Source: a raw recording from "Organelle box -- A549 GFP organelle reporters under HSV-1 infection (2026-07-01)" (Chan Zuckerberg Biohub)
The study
Live A549 human lung adenocarcinoma cells, each well carrying one GFP-tagged organelle marker, are left uninfected or given mCherry-tagged herpes simplex virus 1 (HSV-1) at MOI 3 and filmed on a spinning-disk confocal.

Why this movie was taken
It is one of many fields in a systematic collection and was not chosen for what it shows. This is an infected field, well B1; uninfected controls with the same marker are in well A1. Four panels show one field. Top left: GFP-tagged NPM1, a nucleolus marker (maximum projection, which may not span the cells' whole depth). Top right: label-free phase, one plane. Bottom left: the virus's mCherry, which fills infected cells, one plane. Bottom right: Hoechst (DNA), one plane. There are 7 frames, at 0, 3, 6, 9, 12, 15 and 18 h after virus was added; 0.351 µm per pixel. Cells can move, divide or detach unseen between frames. Fluorescence has fixed contrast with gamma 0.7, and the brightest parts can saturate. Bleaching, drift and focus are not corrected. Fields of one well may overlap and are not independent replicates.

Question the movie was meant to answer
Do the NPM1 signal, the DNA stain, the viral mCherry signal and the cells' shape change over 18 h after HSV-1 is added, and if so when and in which cells?

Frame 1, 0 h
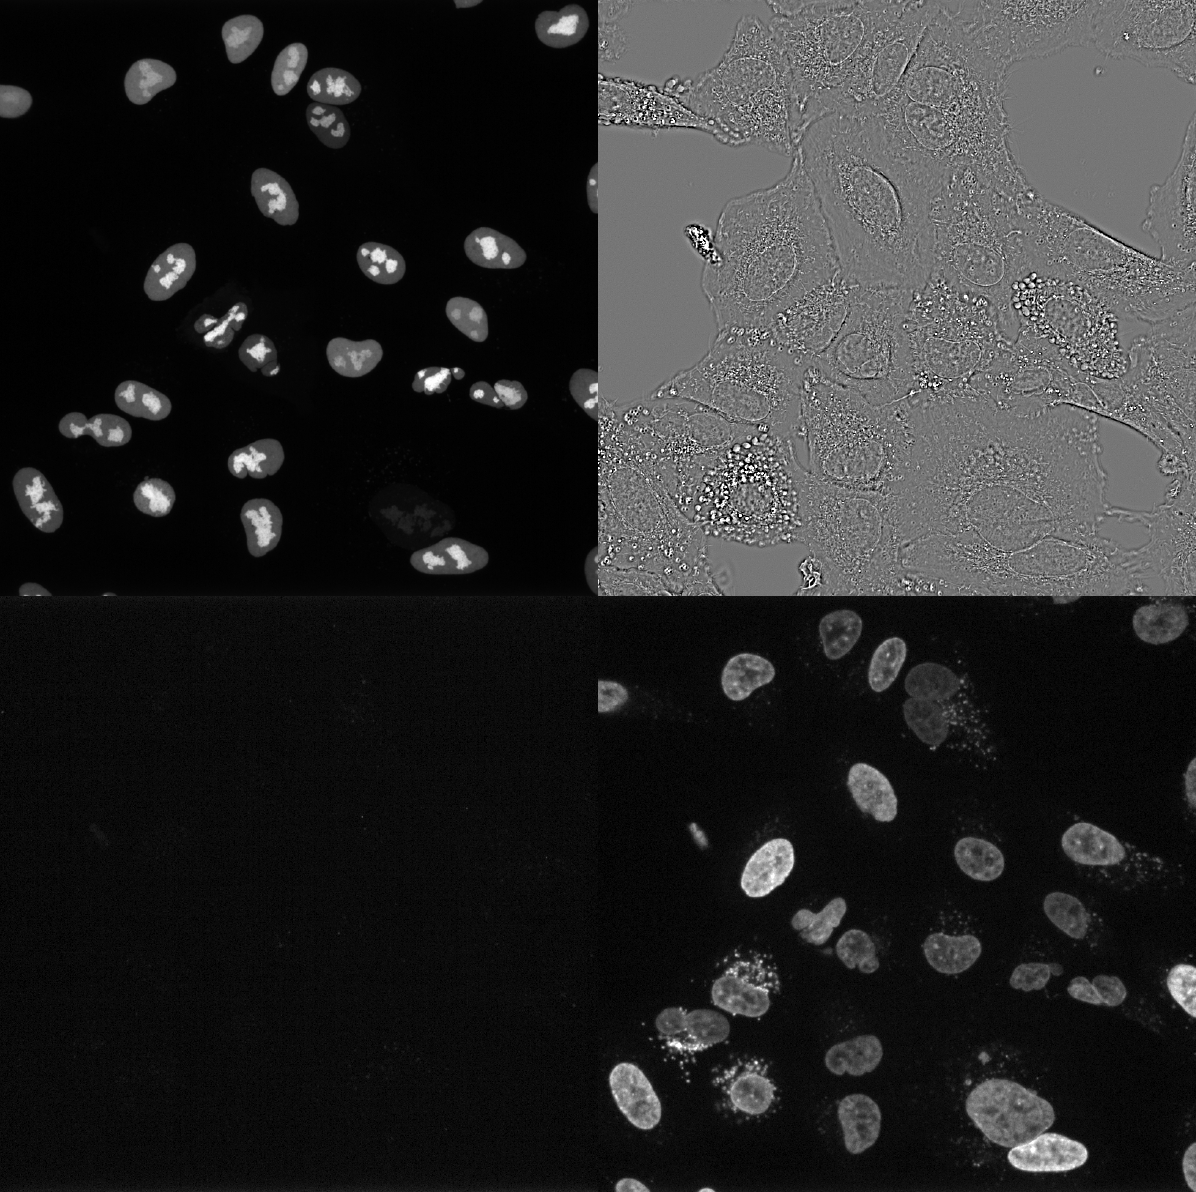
These A549 lung carcinoma cells are at their pre-expression baseline: no cell yet makes detectable viral mCherry, and the nucleoli are still intact. NPM1 is an abundant, oligomer-forming protein of the nucleolar granular component, where ribosomal subunits are assembled, and it exchanges with a nucleoplasmic pool. Both pools are visible here, as dense, often lobed nucleoli within a dimmer nucleoplasm. Tagged NPM1 levels vary between cells, and one very large nucleus, perhaps polyploid, carries little of it.

The cells are flat and spread, in contact with neighbours around open gaps. A few are packed with refractile granules, possibly lipid droplets or vesicles, and several nuclei are lobed or fragmented, so some irregularity precedes any viral effect. Hoechst shows textured chromatin filling the nuclei; the puncta beside some nuclei are probably dye held in lysosomes, although mitochondrial DNA or other cytoplasmic DNA is possible.

In other work, HSV-1 capsids deliver DNA through nuclear pores, viral genes switch on in a cascade, and replication compartments expand, pushing host chromatin outward and remodelling nucleoli. At MOI 3, about 95% of cells would receive virus if infection were random and efficient. The experiment asks when each cell expresses mCherry, and whether NPM1, chromatin and cell shape change with it.

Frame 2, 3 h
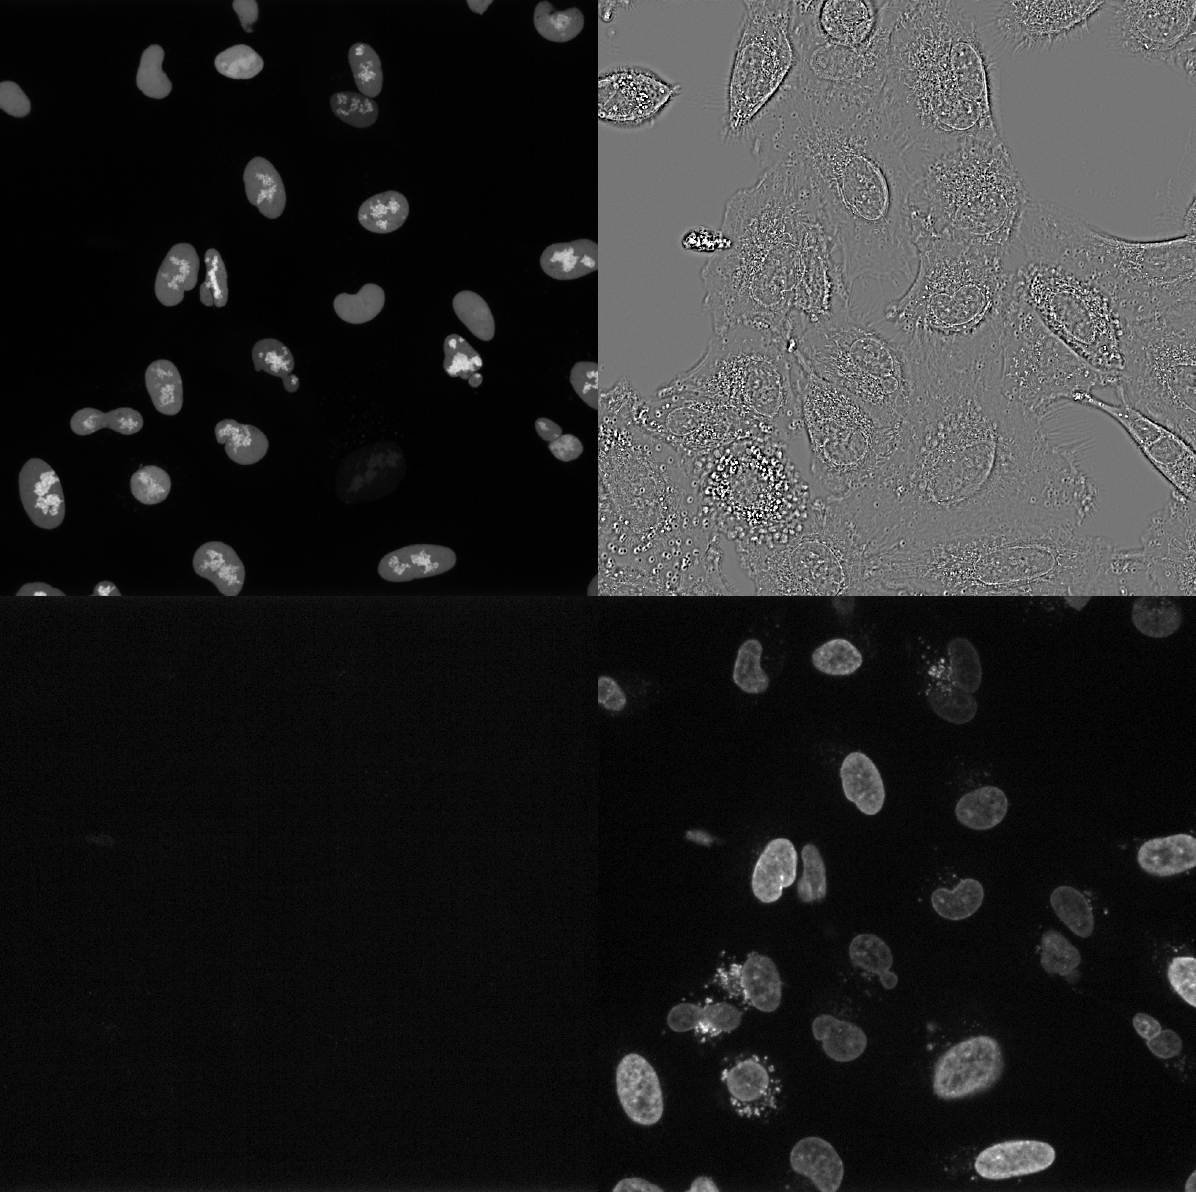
Nucleoli are loosening before any viral mCherry is detectable. In most nuclei NPM1 has gone from dense, smooth-edged lobes to dimmer, frayed, granular networks. In the kidney-shaped nucleus and its oval neighbour, where nucleolar contrast was already weak at 0 h, NPM1 is now almost uniform through the nucleoplasm. Because the nucleoplasm stays as bright or brighter while the nucleoli fade, NPM1 is more likely redistributing than being lost. A few nuclei, including the very narrow one, keep dense nucleoli, so cells are out of step.

Uninfected wells imaged the same way keep dense, smooth nucleoli at 3 h, so Hoechst or light alone does not explain the fraying; infection, with mCherry lagging, is the likely cause. The fraying resembles the nucleolar dispersal other work reports when CDK9, the main RNA polymerase II kinase, is inhibited; blocking polymerase II with alpha-amanitin did much less (PMC10723795). The HSV-1 immediate-early protein ICP22 binds and inhibits CDK9 (PMC4169428), so it is a candidate, though nothing here reports it.

Hoechst still fills the nuclei without obvious replication compartments. Several cells have migrated or narrowed, and one near the top edge is rounded, but most remain spread.

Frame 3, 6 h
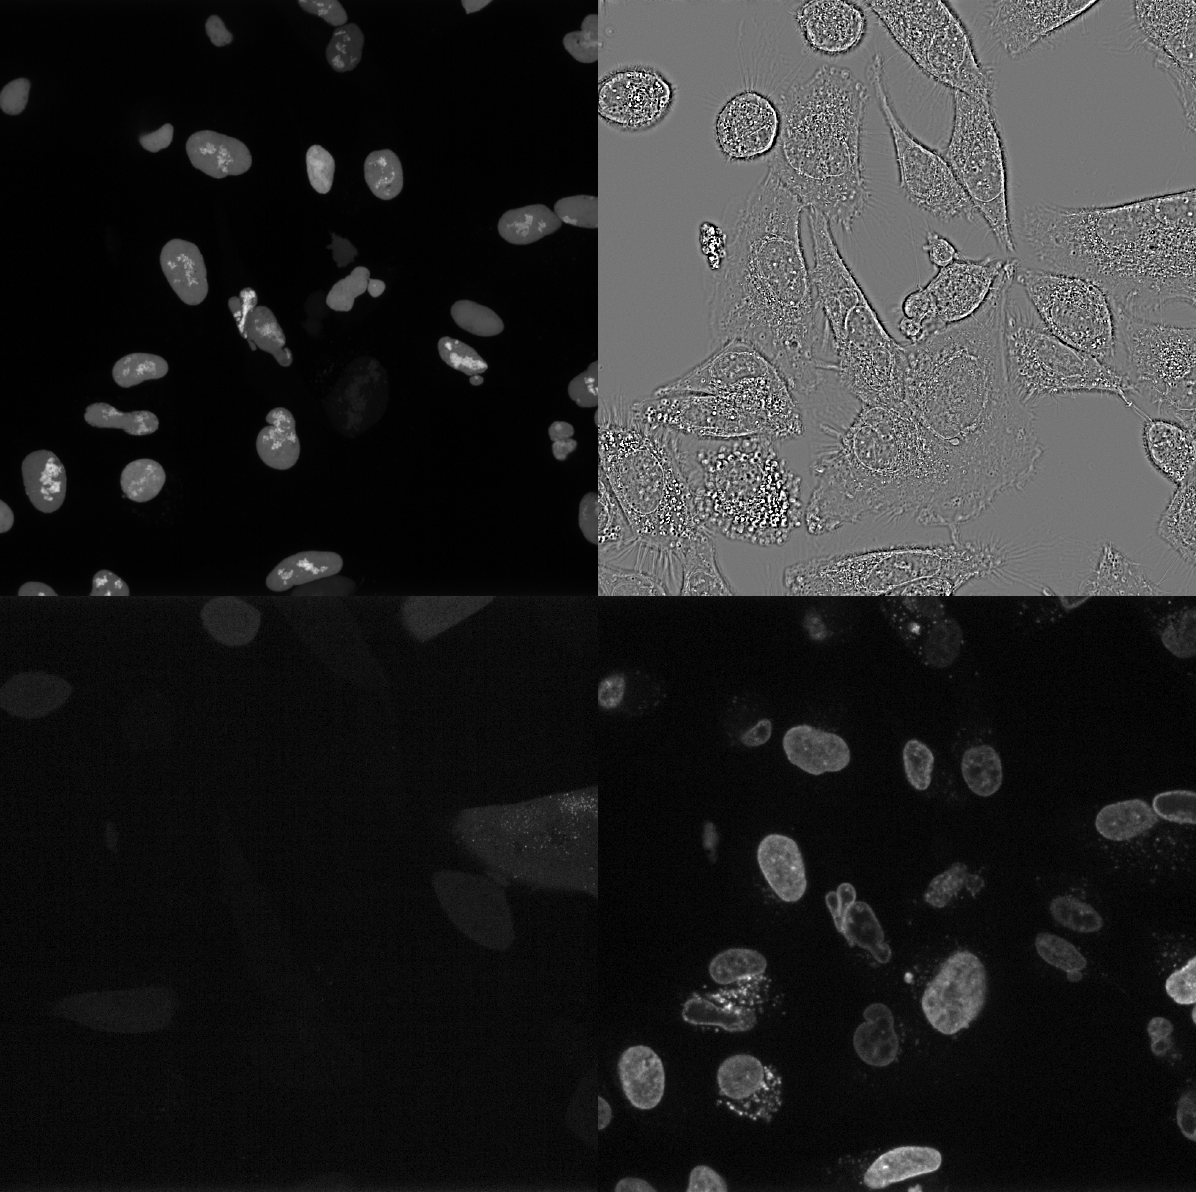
HSV-1 gene expression has become detectable, and cells reach it out of step. The large cell body at the right edge has the strongest mCherry, with bright puncta; several others fill weakly, and many remain near background. One weak expresser contains the oval nucleus whose NPM1 was already nearly uniform at 3 h, so at least here nucleolar change preceded detectable mCherry, strengthening infection as its cause. The order is not universal: the weakly mCherry-positive cell with the dumbbell nucleus still has NPM1 patches.

That dumbbell nucleus, one near the strongest mCherry signal and the nuclei of the narrow central spindle cell now have a Hoechst-poor interior and a bright rim, a change not seen in uninfected nuclei. Expanding viral replication compartments probably push host chromatin outward, though no viral DNA or protein marker confirms this. The spindle cell is barely above mCherry background, so chromatin is remodelled there with very little reporter. It shares its faint level with the lobed-nucleus cell below it, so the two may already be joined.

Cells retract and round, widening gaps and leaving thin fibres, whereas uninfected cells stay spread. What is probably the kidney-nucleus cell has shrunk and blebbed, with a lobed nucleus and weak GFP in a protrusion. Without clear mCherry, its injury or death cannot be assigned to late infection.

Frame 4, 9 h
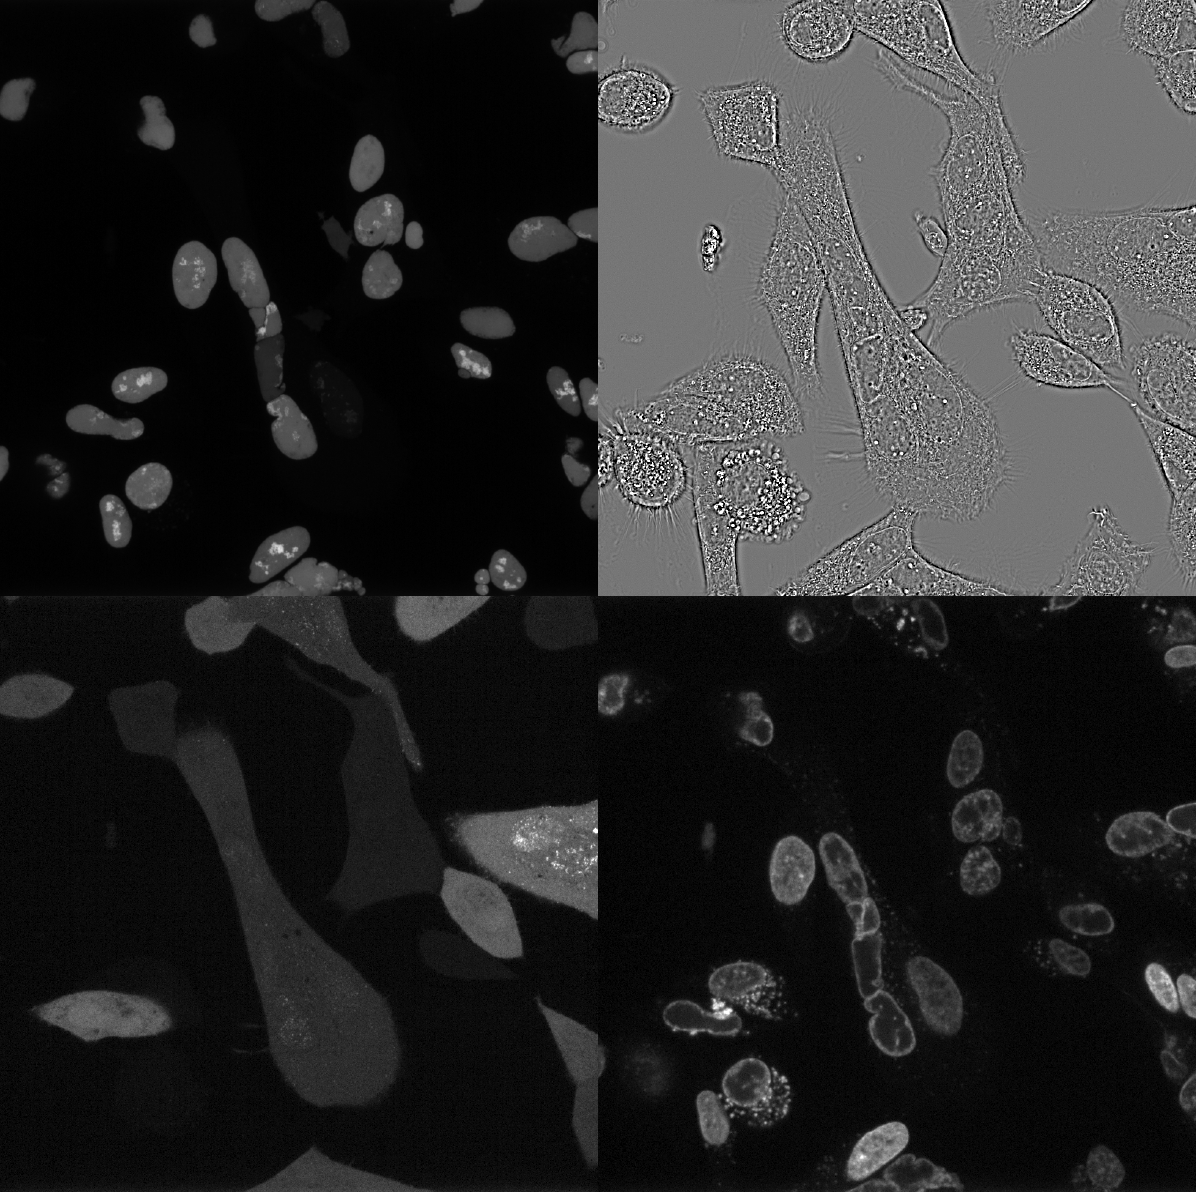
Infected cells now appear to be fusing while viral gene expression climbs. In the centre, the spindle cell and lobed-nucleus cell, equally faint at 6 h, share one unbroken outline and nearly uniform mCherry with the huge, NPM1-poor nucleus, whose cell was then at background. Overlapping cells would probably show intensity steps, like the nearly twofold one against the dimmer cell touching the upper end. Viral glycoproteins gB, gD and gH/gL on infected cell surfaces probably drive this fusion, as in other syncytial HSV-1 infections.

A dimmer, evenly filled body nearby encloses three nuclei and a small fragment where two narrow cells and the blebbed cell stood apart at 6 h. It is probably a second syncytium, so the blebbed cell more likely fused than died.

Cells that were weakly positive at 6 h have brightened strongly. Row nuclei and the dumbbell show Hoechst-rimmed, emptied interiors, consistent with expanding replication compartments. NPM1 is largely nucleoplasmic there, with patches remaining, and one row nucleus already carries much less than its neighbours. A few nuclei elsewhere, notably near the bottom edge, keep dense nucleoli.

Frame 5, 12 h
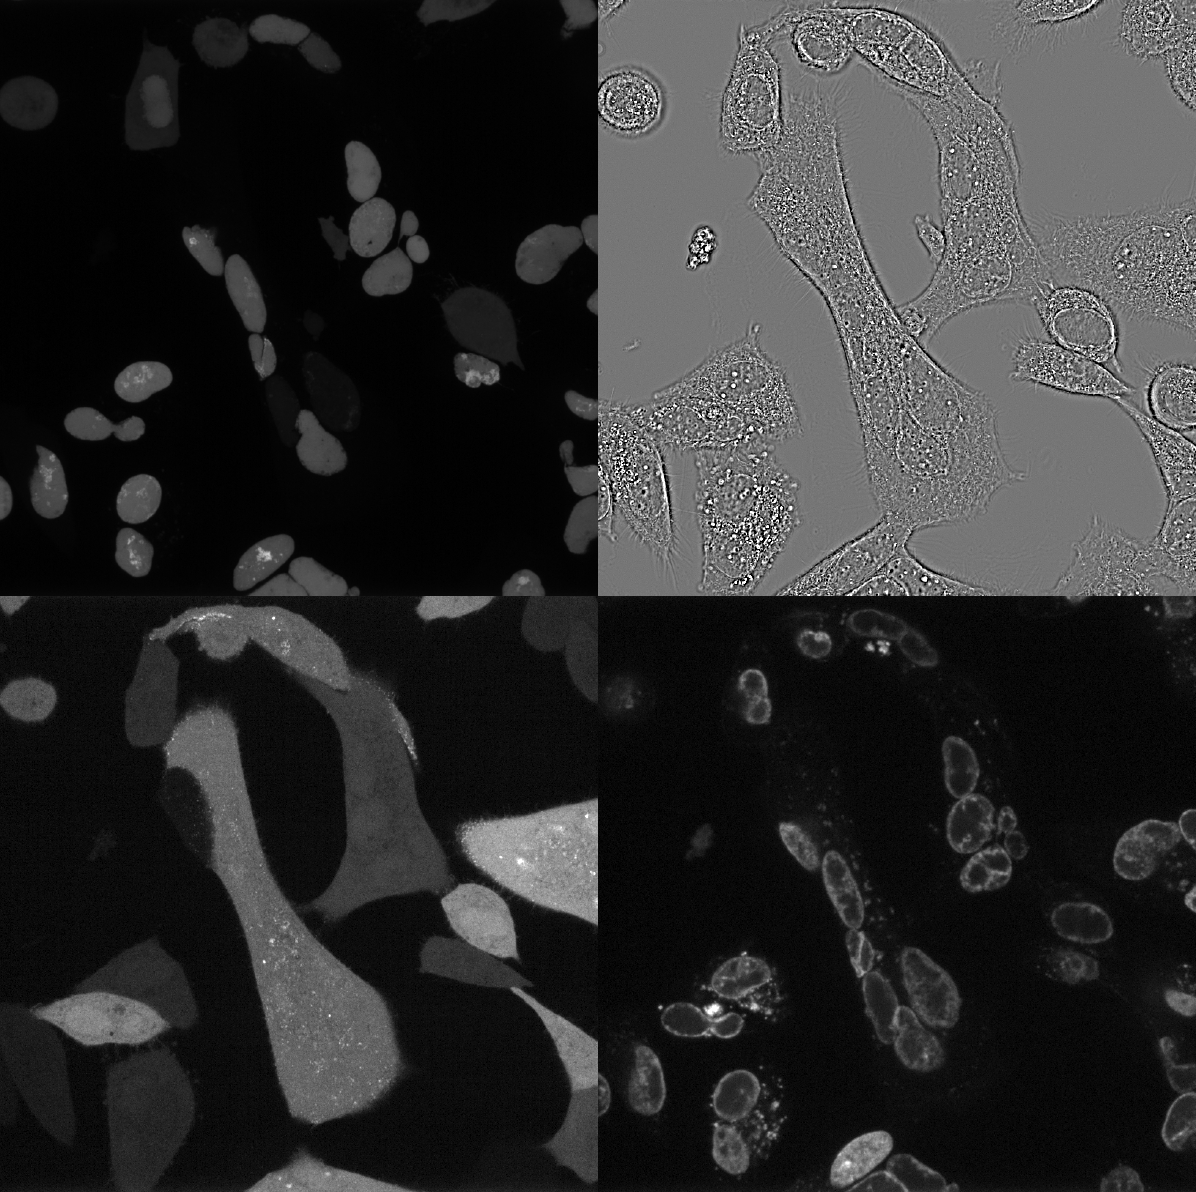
NPM1 loses its nuclear confinement in several infected cells while infection spreads to late expressers. The strongly mCherry-positive cell beside the brightest one, and two rounded cells near the left and top edges, now have GFP as bright in the cytoplasm as in the nucleus; all three were nuclear at 9 h. A spread cell near the upper left is partway there, with nuclear GFP still about twice the cytoplasmic level. Where in focus, Hoechst still outlines an emptied or rimmed nucleus, which argues against mitosis, so the nuclear envelope or nuclear transport has probably become leaky, or NPM1 is being exported. HSV-1 dilates nuclear pores in Vero cells (PMC6584977).

The syncytium has brightened as a unit and gained mCherry puncta, perhaps virus assemblies or endolysosomal material. Its dim row nucleus has lost most of its remaining NPM1 while its neighbours keep much more. The narrow cell pressed along its flank stays much dimmer, so contact alone has not caused fusion.

Cells at the lower left, near background at 9 h, now express weakly, through delayed expression or secondary spread. In the three-nucleus syncytium, chromatin has become rimmed and NPM1 more uniform despite modest mCherry, so nuclear remodelling does not simply track mCherry level. A few nuclei keep NPM1 patches.

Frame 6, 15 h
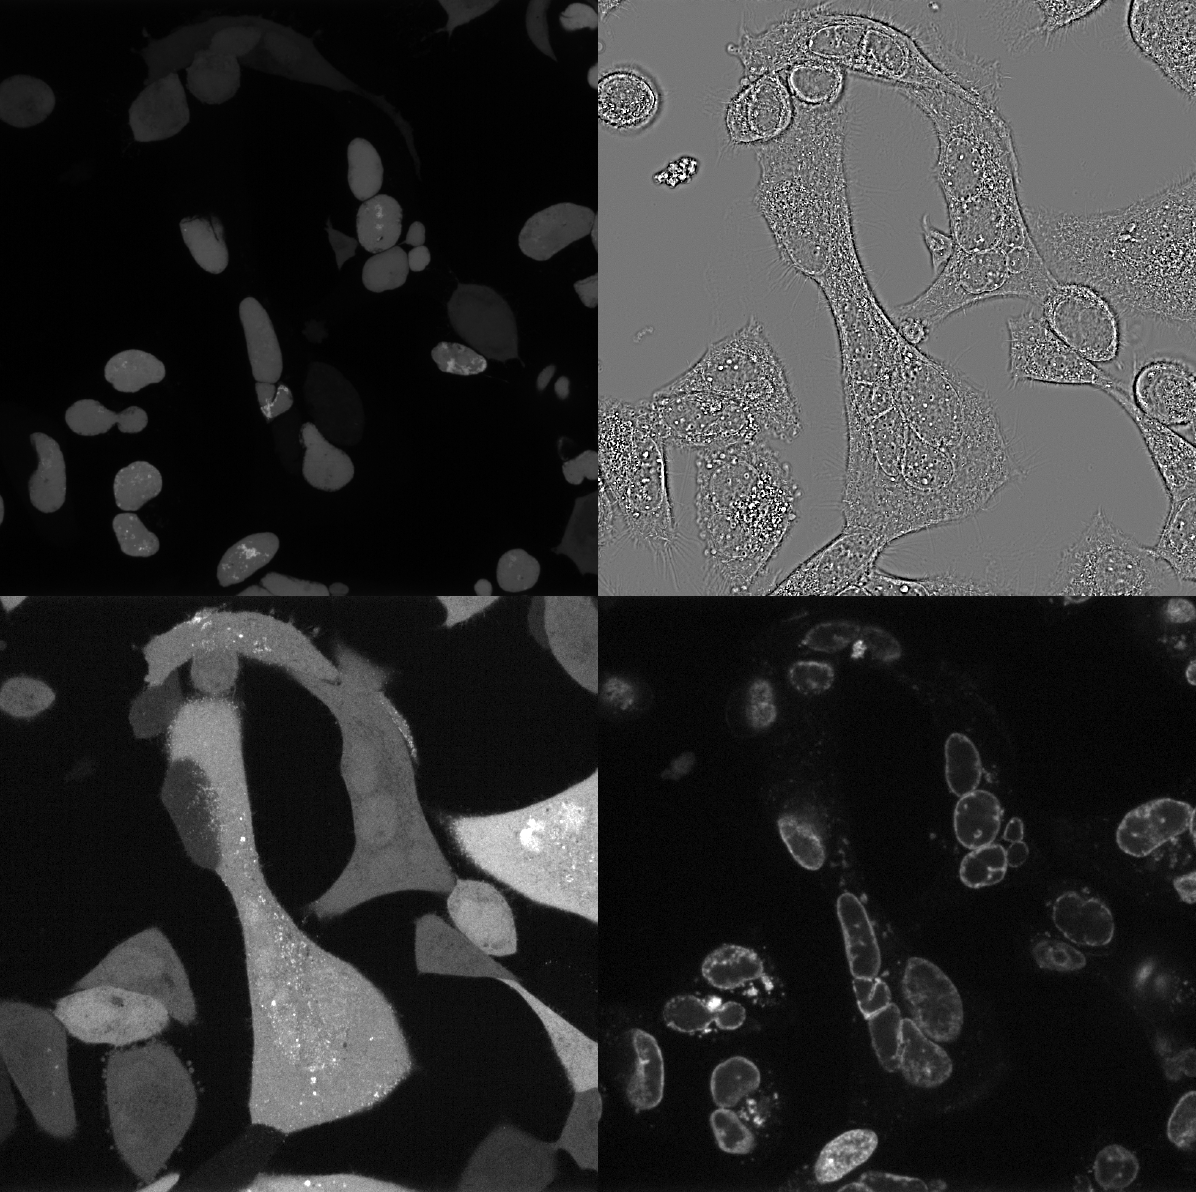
Late infection is advancing, and loss of NPM1's nuclear confinement has reached more cells. The arched cell near the top, whose NPM1 was nuclear at 12 h, now has dim GFP throughout its body and about a twofold nuclear excess, while Hoechst rims persist; a cell at the right edge has changed the same way. Leakage or altered transport remains likelier than mitosis. The upper-left cell that already had partly diffuse GFP has rounded up and lost its nuclear excess.

The syncytium has drawn its nuclei into a tighter cluster, with the elongated one moving against the others, perhaps along microtubules as in other syncytia. One row nucleus is now almost empty of NPM1, as dim as the huge one, although its neighbours stay bright. Its mCherry puncta have multiplied beside the nuclei, consistent with virus-assembly or endolysosomal membranes. The flank cell remains distinctly dimmer and unfused, although puncta now line their shared border.

The lower-left cells have brightened, and several have lost NPM1 patches. Near the bottom edge, a nucleus that keeps a dense nucleolus and filled, textured chromatin appears to lie in a weakly mCherry-positive cell, suggesting late or limited infection.

